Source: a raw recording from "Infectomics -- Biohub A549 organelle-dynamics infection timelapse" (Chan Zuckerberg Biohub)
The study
Live A549 human lung adenocarcinoma cells carrying a fluorescent organelle reporter are imaged in 3D over time on Mantis, a label-free and light-sheet fluorescence microscope, either uninfected or infected with Zika or dengue virus.

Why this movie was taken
It is one of 12 dengue fields (MOI 5, wells B2 and C4) filmed with this marker, alongside 12 uninfected fields, for a collection on organelle dynamics during infection. It was not chosen for what it shows. Top panel: green is TOMM20 (mitochondria); magenta is an mCherry viral infection sensor. From general knowledge, not the record, such sensors are anchored in the endoplasmic reticulum and move into the nucleus once the viral protease cuts them. Bottom panel: label-free phase of the same field, one plane. There are 50 frames, 28 min apart, from 4.5 to 27.37 h after infection (taking the archive's 'hours post perturbation' as the first frame), at 0.189 µm per pixel. Fluorescence is a projection that may not span the cells' whole depth, shown with fixed contrast and gamma 0.7; the brightest parts can saturate. Bleaching, drift and focus are uncorrected. Fields of one well may overlap.

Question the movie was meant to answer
What happens to the sensor signal, the mitochondria and the cells' appearance over this period after dengue virus is added?

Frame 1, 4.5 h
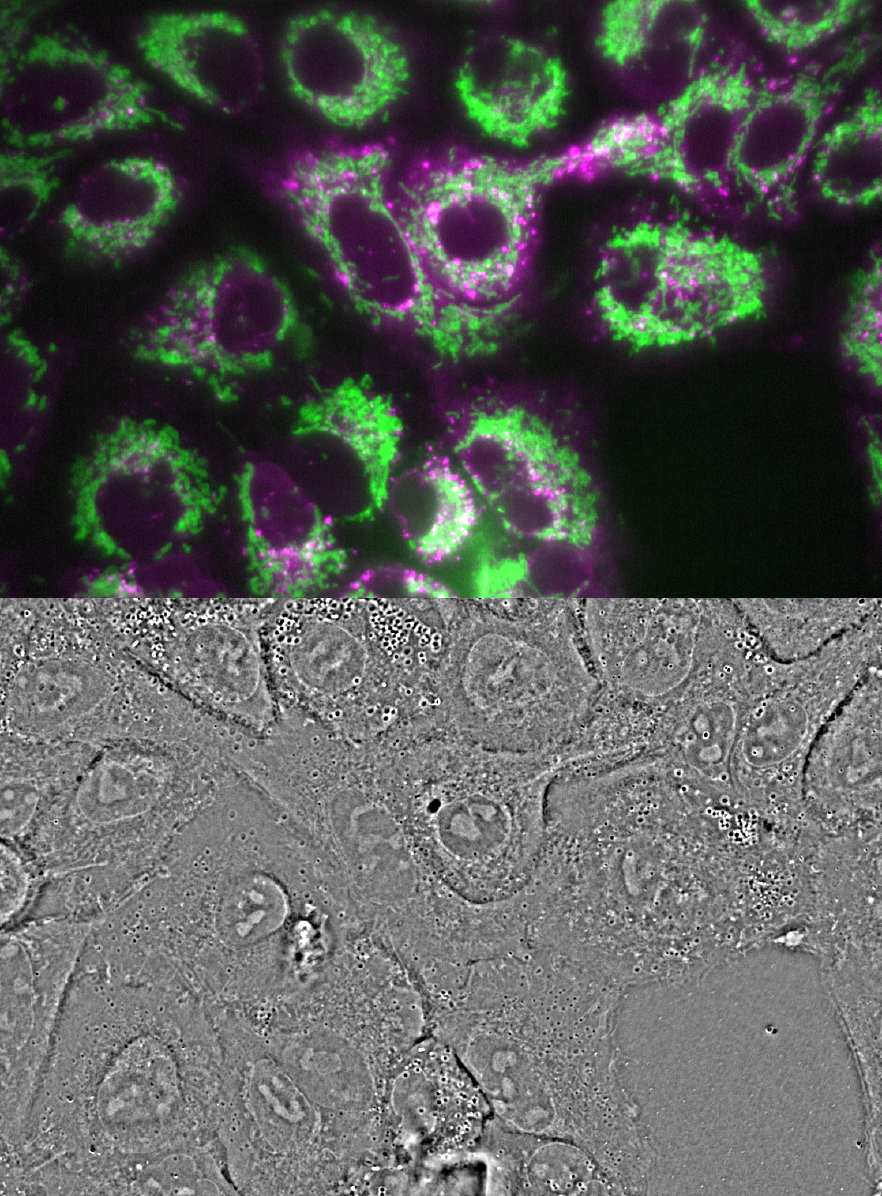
These A549 lung epithelial cells carry two reporters: TOMM20, a receptor of the import machinery in the outer mitochondrial membrane, and a sensor for dengue protease. Dengue enters by endocytosis and its RNA is translated at the ER, where the viral protease NS2B-NS3 cuts the polyprotein. If the sensor works as such designs usually do, that protease also frees mCherry to enter the nucleus, so nuclear signal would report viral translation in each cell. In other work dengue has been reported both to elongate mitochondria by restraining fission and to fragment them by cleaving mitofusins, so either outcome is possible here.

At 4.5 h most cells look to be at or before the start of viral protein production. Their nuclei are darker in mCherry than the surrounding cytoplasm, or only faintly hazy; one nucleus is somewhat brighter, which could be early cleavage, baseline leak or out-of-focus light. Sensor level varies widely between cells, and its bright perinuclear puncta are probably lysosomes or aggregates holding mCherry. Mitochondria crowd around the nuclei as dense networks, with short tubules resolvable at their edges. In phase, the cells are flat and spread around one cell-free gap, with intact nuclei and clear nucleoli; some are rich in droplets or vesicles, and a small one looks heavily granular.

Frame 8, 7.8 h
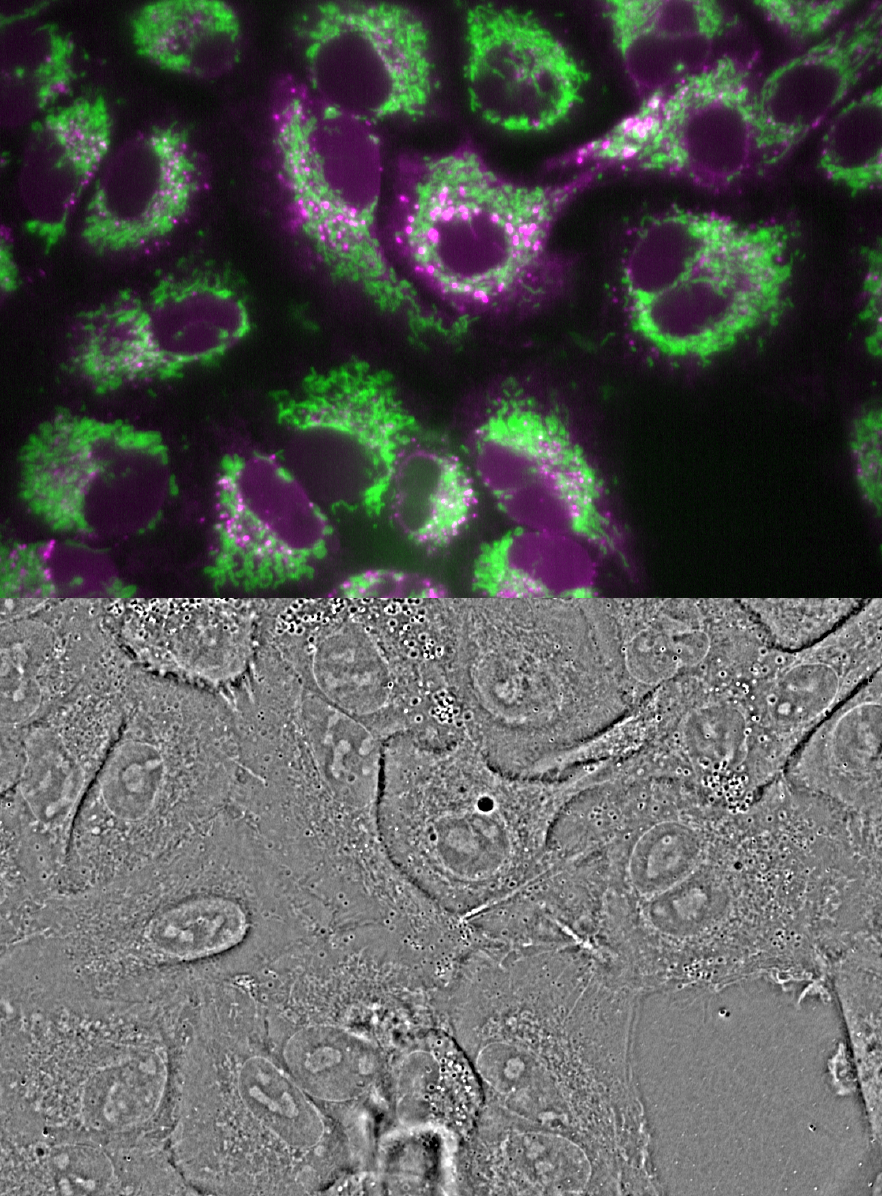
Viral protease activity is still not evident: over these three hours the cells mainly move and rearrange their organelles. Several nuclei carry a slightly clearer mCherry haze, including that of the long cell beside the sensor-rich one. The brightest were already hazy at 4.5 h, and the sensor-rich cell's nucleus stays darker than its cytoplasm, so early cleavage remains possible but unproven. In that cell the puncta become larger and rounder, probably as lysosomes or aggregates merge, which need not involve infection.

Mitochondria remain tubular, with no general fragmentation or elongation. In some cells they shift around the nucleus: the lower-left cell turns a surrounding ring into a one-sided cap between about 5.4 and 6.4 h, and the long cell's network gathers along one flank as its nucleus moves. Microtubule motors and nuclear repositioning during migration would explain this without invoking the virus. The cells stay spread, with intact nuclei and nucleoli, so there is no widespread cytopathic effect.

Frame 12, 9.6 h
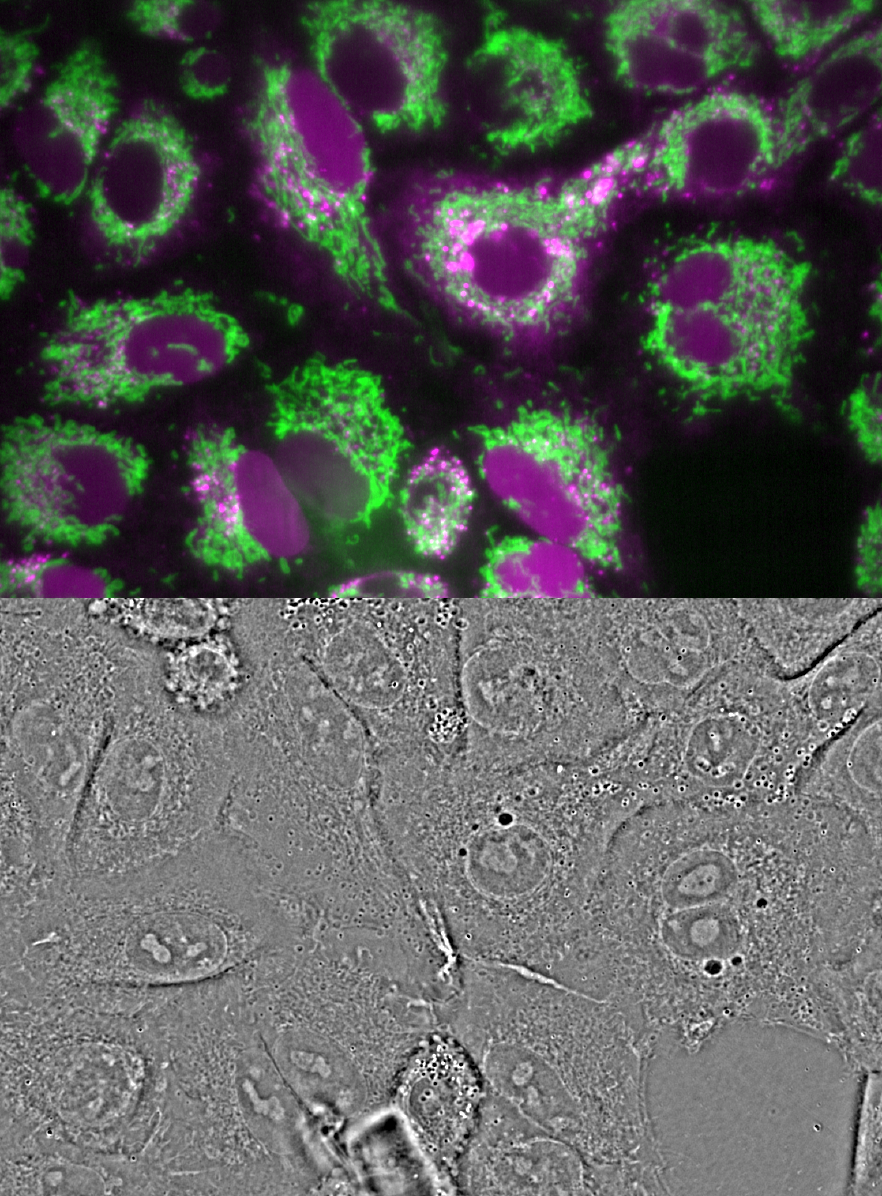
Dengue protease has probably become active in a subset of cells. mCherry builds up steadily in the nuclei of the long cell, the elongated cell beside the gap and its neighbour, and later and more weakly in the binucleate cell, whose two nuclei brighten together as expected from a shared cytoplasm. Nuclei such as the ring-shaped cell's at upper left stay dark, which argues against a field-wide focus or exposure change. The long cell's haze at 7.8 h now looks more like early cleavage. The sensor-rich cell begins to respond too: its nucleus is still dimmer than its cytoplasm but gains about 60% between 7.8 and 9.6 h while the cytoplasm hardly changes, and its puncta clump beside it. Its nucleus had stayed nearly flat until about 7.3 h, so abundant sensor alone does not fill a nucleus.

Mitochondria stay tubular even in the responding cells, so viral translation apparently precedes any gross network change. At the upper edge, a cell rounds up at 8.7 h and two small rounded bodies follow by 9.2 h, probably a division, though their blebbed surfaces leave death possible. The small granular cell rounds up, its mitochondria spreading over its nucleus, perhaps from stress.

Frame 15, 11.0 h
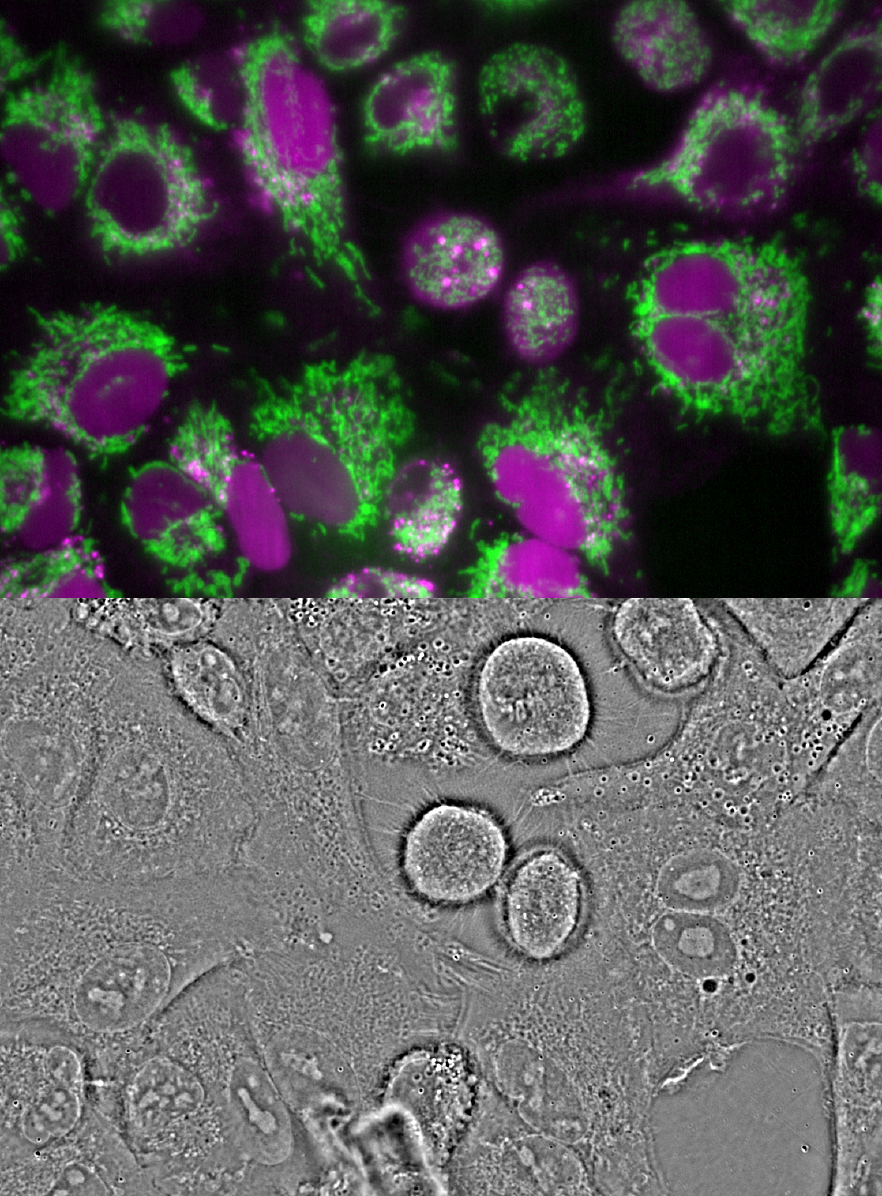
A wave of mitosis crosses the field while the protease-positive subset keeps advancing. The lower-left cell rounds by 10.1 h and is two cells by 10.6 h, whose nuclei have re-formed by 11.0 h. The sensor-rich cell and an upper cell round by 10.6 h and are paired by 11.0 h, when two more are round, one with a chromosome-like band in phase. Retraction fibres tether the rounded cells to the substrate.

Their mitochondria break into short, dispersed pieces, as expected from CDK1-driven Drp1 fission in mitosis, so this is not evidence of viral fragmentation. The sensor-rich cell's puncta pass to both daughters. Mitosis also mixes nuclear and cytoplasmic mCherry, so newly divided cells are poor protease readouts.

mCherry keeps rising in non-dividing nuclei, including the binucleate pair and the left-hand oval cell, while the ring-shaped cell stays dark. A small rounded body from the upper-edge event now spreads with clear nucleoli, strengthening the case for division over death.

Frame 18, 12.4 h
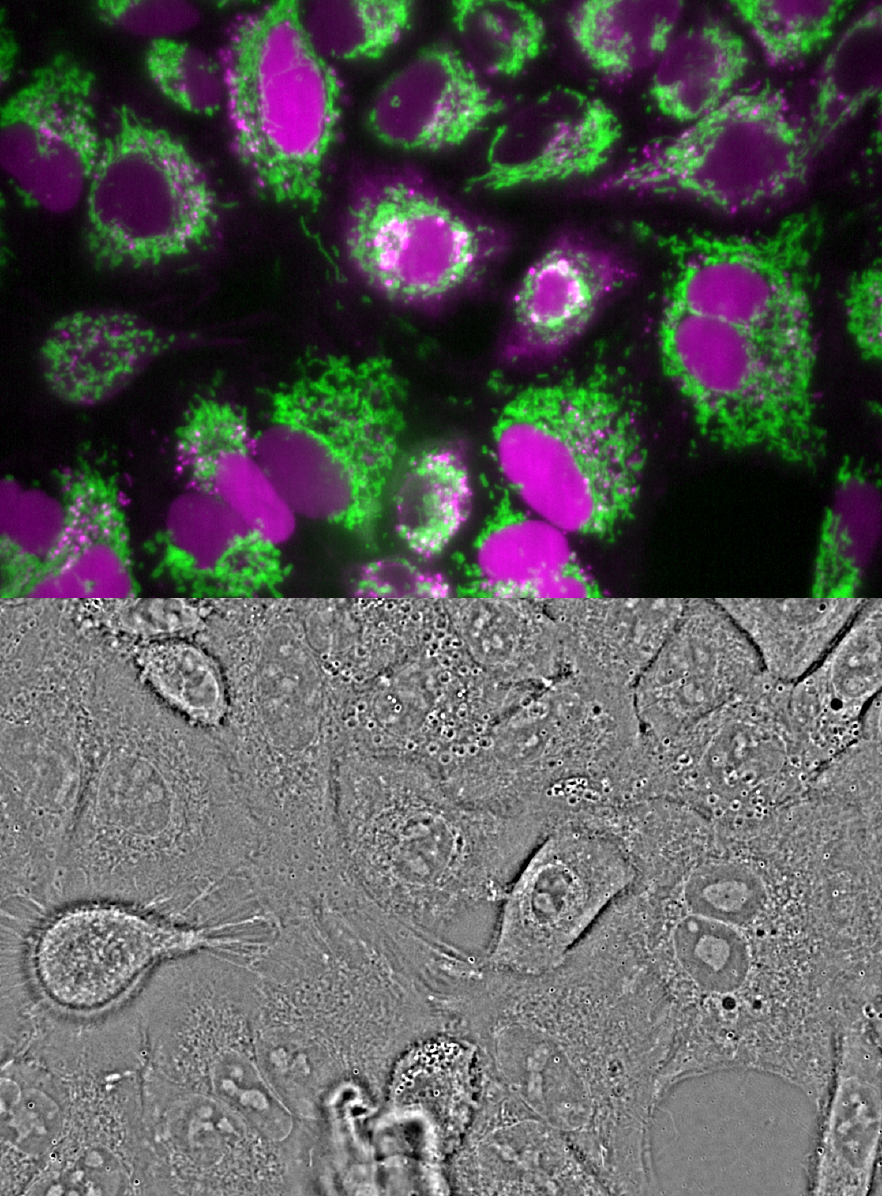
Dengue protease probably keeps freeing mCherry in the sensor-rich cell's daughters as they leave mitosis. Both respread with re-formed nuclei by 11.5 h, and mCherry then climbs in those nuclei to 12.4 h, above the outer cytoplasm. Re-import of mCherry freed before division contributes, because the mother's nucleus had already begun to brighten, but it had stayed dimmer than her cytoplasm, so the continuing climb fits new cleavage as well. The upper cell with the chromosome band supports this: it splits by 11.5 h, flattens by 12.0 h, and its daughters' nuclei stay dark, so division alone need not fill a nucleus, though those cells hold less sensor. In an uninfected field of the same experiment, the daughters of a dividing sensor-rich cell also keep dark nuclei.

The left-hand oval cell, already protease-positive, rounds up abruptly between 12.0 and 12.4 h, trailing retraction fibres. Its nuclear mCherry disperses and its mitochondria scatter as short pieces, probably because its envelope has broken down for mitosis; early death remains possible.

The long cell, binucleate cell and gap-side cells keep accumulating nuclear mCherry with tubular mitochondria. The upper daughters' mitochondria lengthen again, so mitotic fragmentation reverses.

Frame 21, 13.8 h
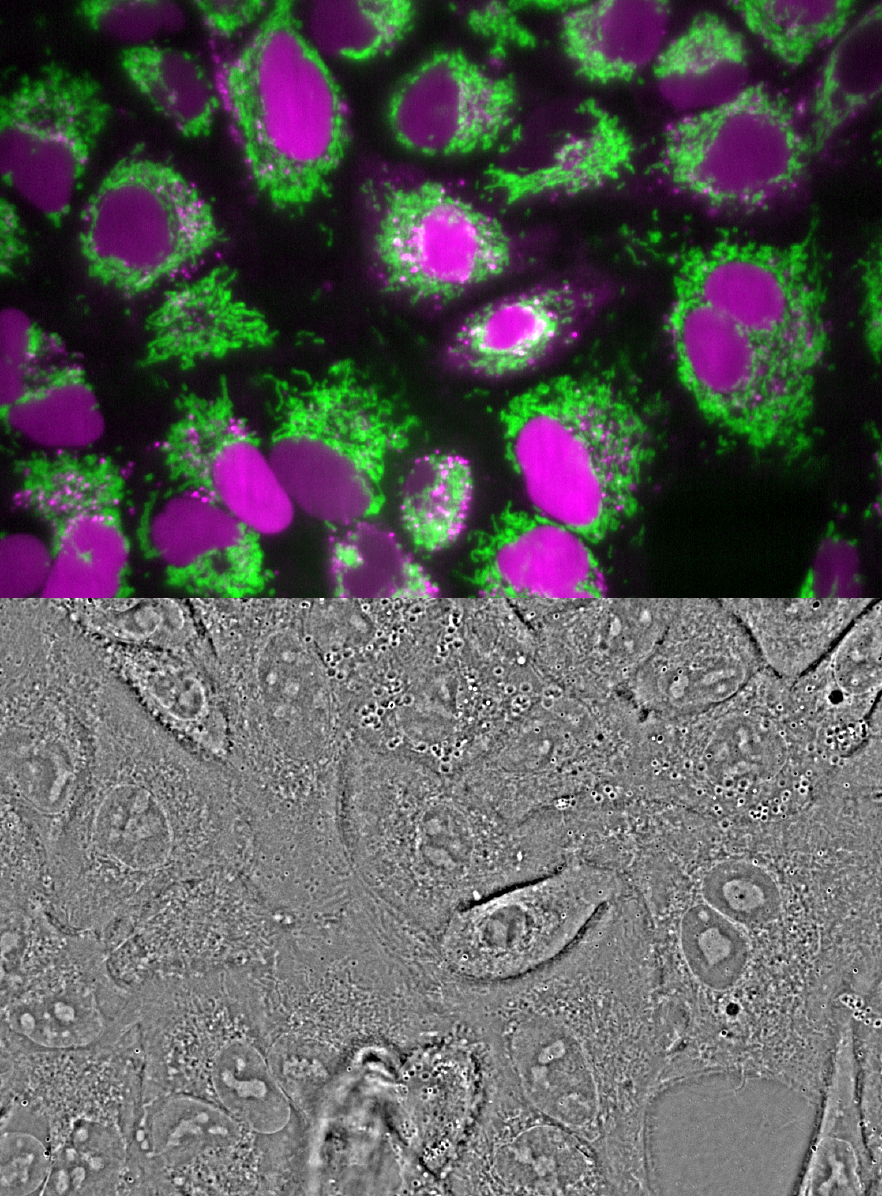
The left-hand oval cell completes a division, so death no longer fits. It elongates with blebbing poles by 12.9 h, typical of late mitosis, then respreads raggedly by 13.4 h. By 13.8 h two mCherry-positive nuclei lie at the left edge, probably its progeny. Next to them spreads a mitochondria-rich patch with no visible nucleus, perhaps a lobe of a daughter or an anucleate fragment from uneven cytokinesis. A cell with apparently active viral protease can thus still enter and leave mitosis. Its short mitochondria are tubules again within about an hour, as expected once mitotic fission ceases.

The sensor-rich daughters' nuclei keep brightening, now matching or outshining their perinuclear puncta. So long after their division, continued cleavage explains this better than post-mitotic re-import. The ring-shaped cell becomes a clear late responder without dividing: its nuclear mCherry has more than tripled since 10.1 h and now exceeds that of its surrounding cytoplasm. Nuclei in uninfected cells of the same experiment show no such rise, which argues against leak. The bright long-cell, gap-side and binucleate nuclei persist, with tubular mitochondria and no spreading cytopathic effect.

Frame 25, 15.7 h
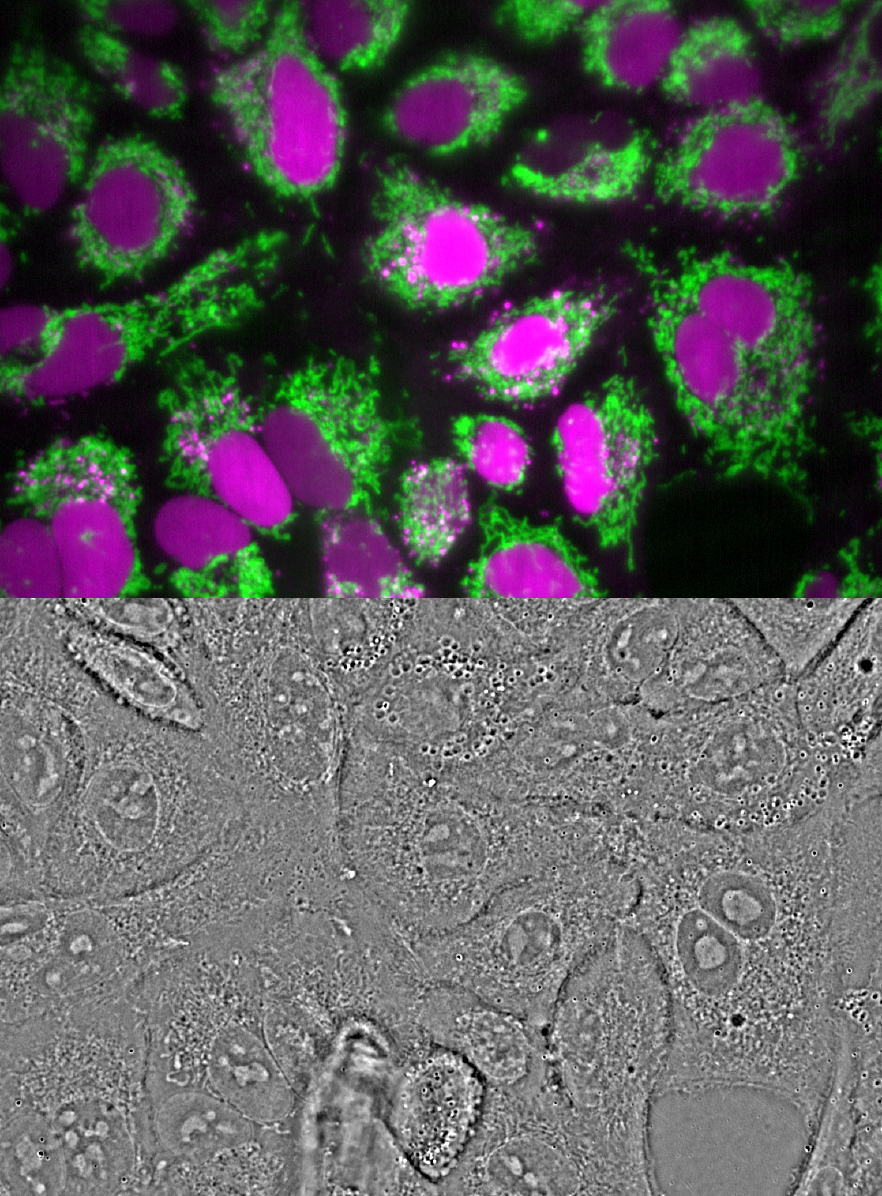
A gap-side cell with active protease divides, showing that its nuclear mCherry is a mobile pool. By 14.8 h, while the cell is still flat, that mCherry floods the cytoplasm, as expected when the nuclear envelope breaks down. Two unequal rounded daughters follow at 15.2 h, and by 15.7 h mCherry is concentrated in both re-formed nuclei. Refilling within one frame points to re-import of already cleaved sensor, unlike the slow rise in the sensor-rich daughters, whose mother had freed little mCherry before mitosis. The dividing cell's mitochondria scatter as short pieces and start regrouping beside the new nuclei.

The mitochondria-rich patch stretches into a band reaching the left-hand daughter, favouring a lobe of that cell over an anucleate fragment. The sensor-rich daughters' nuclei stay intensely bright, near saturation, as the lower daughter flattens and its puncta spread outward. The ring-shaped cell's nuclear mCherry keeps climbing, by about a third over these two hours. Non-dividing cells keep tubular mitochondria, with no general cytopathic effect.

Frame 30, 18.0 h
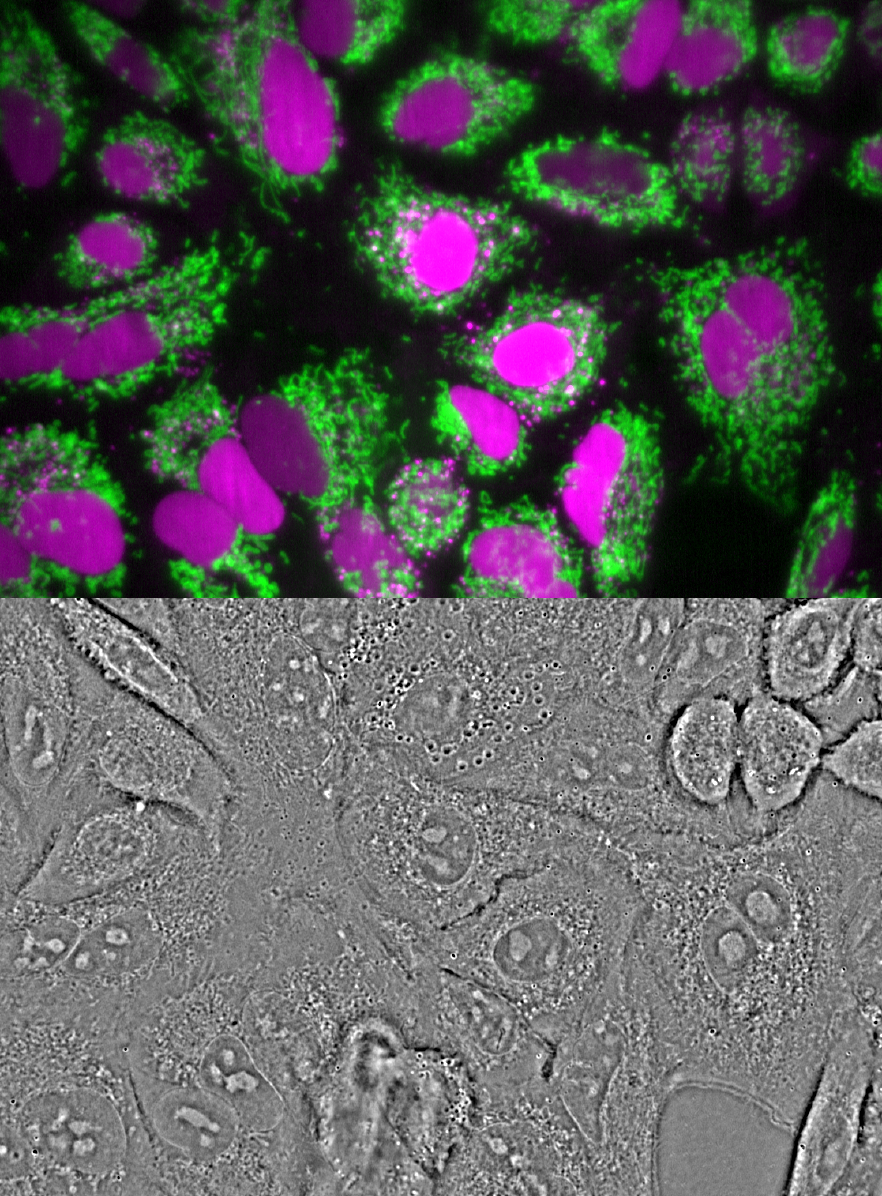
Cell division continues among cells with apparently active dengue protease. The ring-shaped cell, its nucleus now clearly mCherry-positive, rounds up by 17.6 h as the signal disperses, and by 18.0 h two flattening daughters hold mCherry in their nuclei again. That quick refilling points to re-import of already cleaved sensor, consistent with late protease activity in the mother.

An mCherry-positive upper-right cell rounds and splits over the same frames, but its paired daughters are still round with mCherry diffuse, probably because nuclear import has not yet resumed. Its mitochondria are short and scattered, as in the earlier mitoses. A third cell, at the upper-right corner, rounds by 16.6 h and has apparently divided by 17.6 h; the daughter in view holds modest nuclear mCherry by 18.0 h.

The gap-side daughters respread, and one packs its mitochondria against an indented nucleus. The long cell's mitochondria extend as long parallel filaments, perhaps reduced fission, although stretching or better focus could do this. The upper cell with the dimmest nucleus closes its mitochondrial cap into a ring. No general fragmentation or cytopathic effect appears.

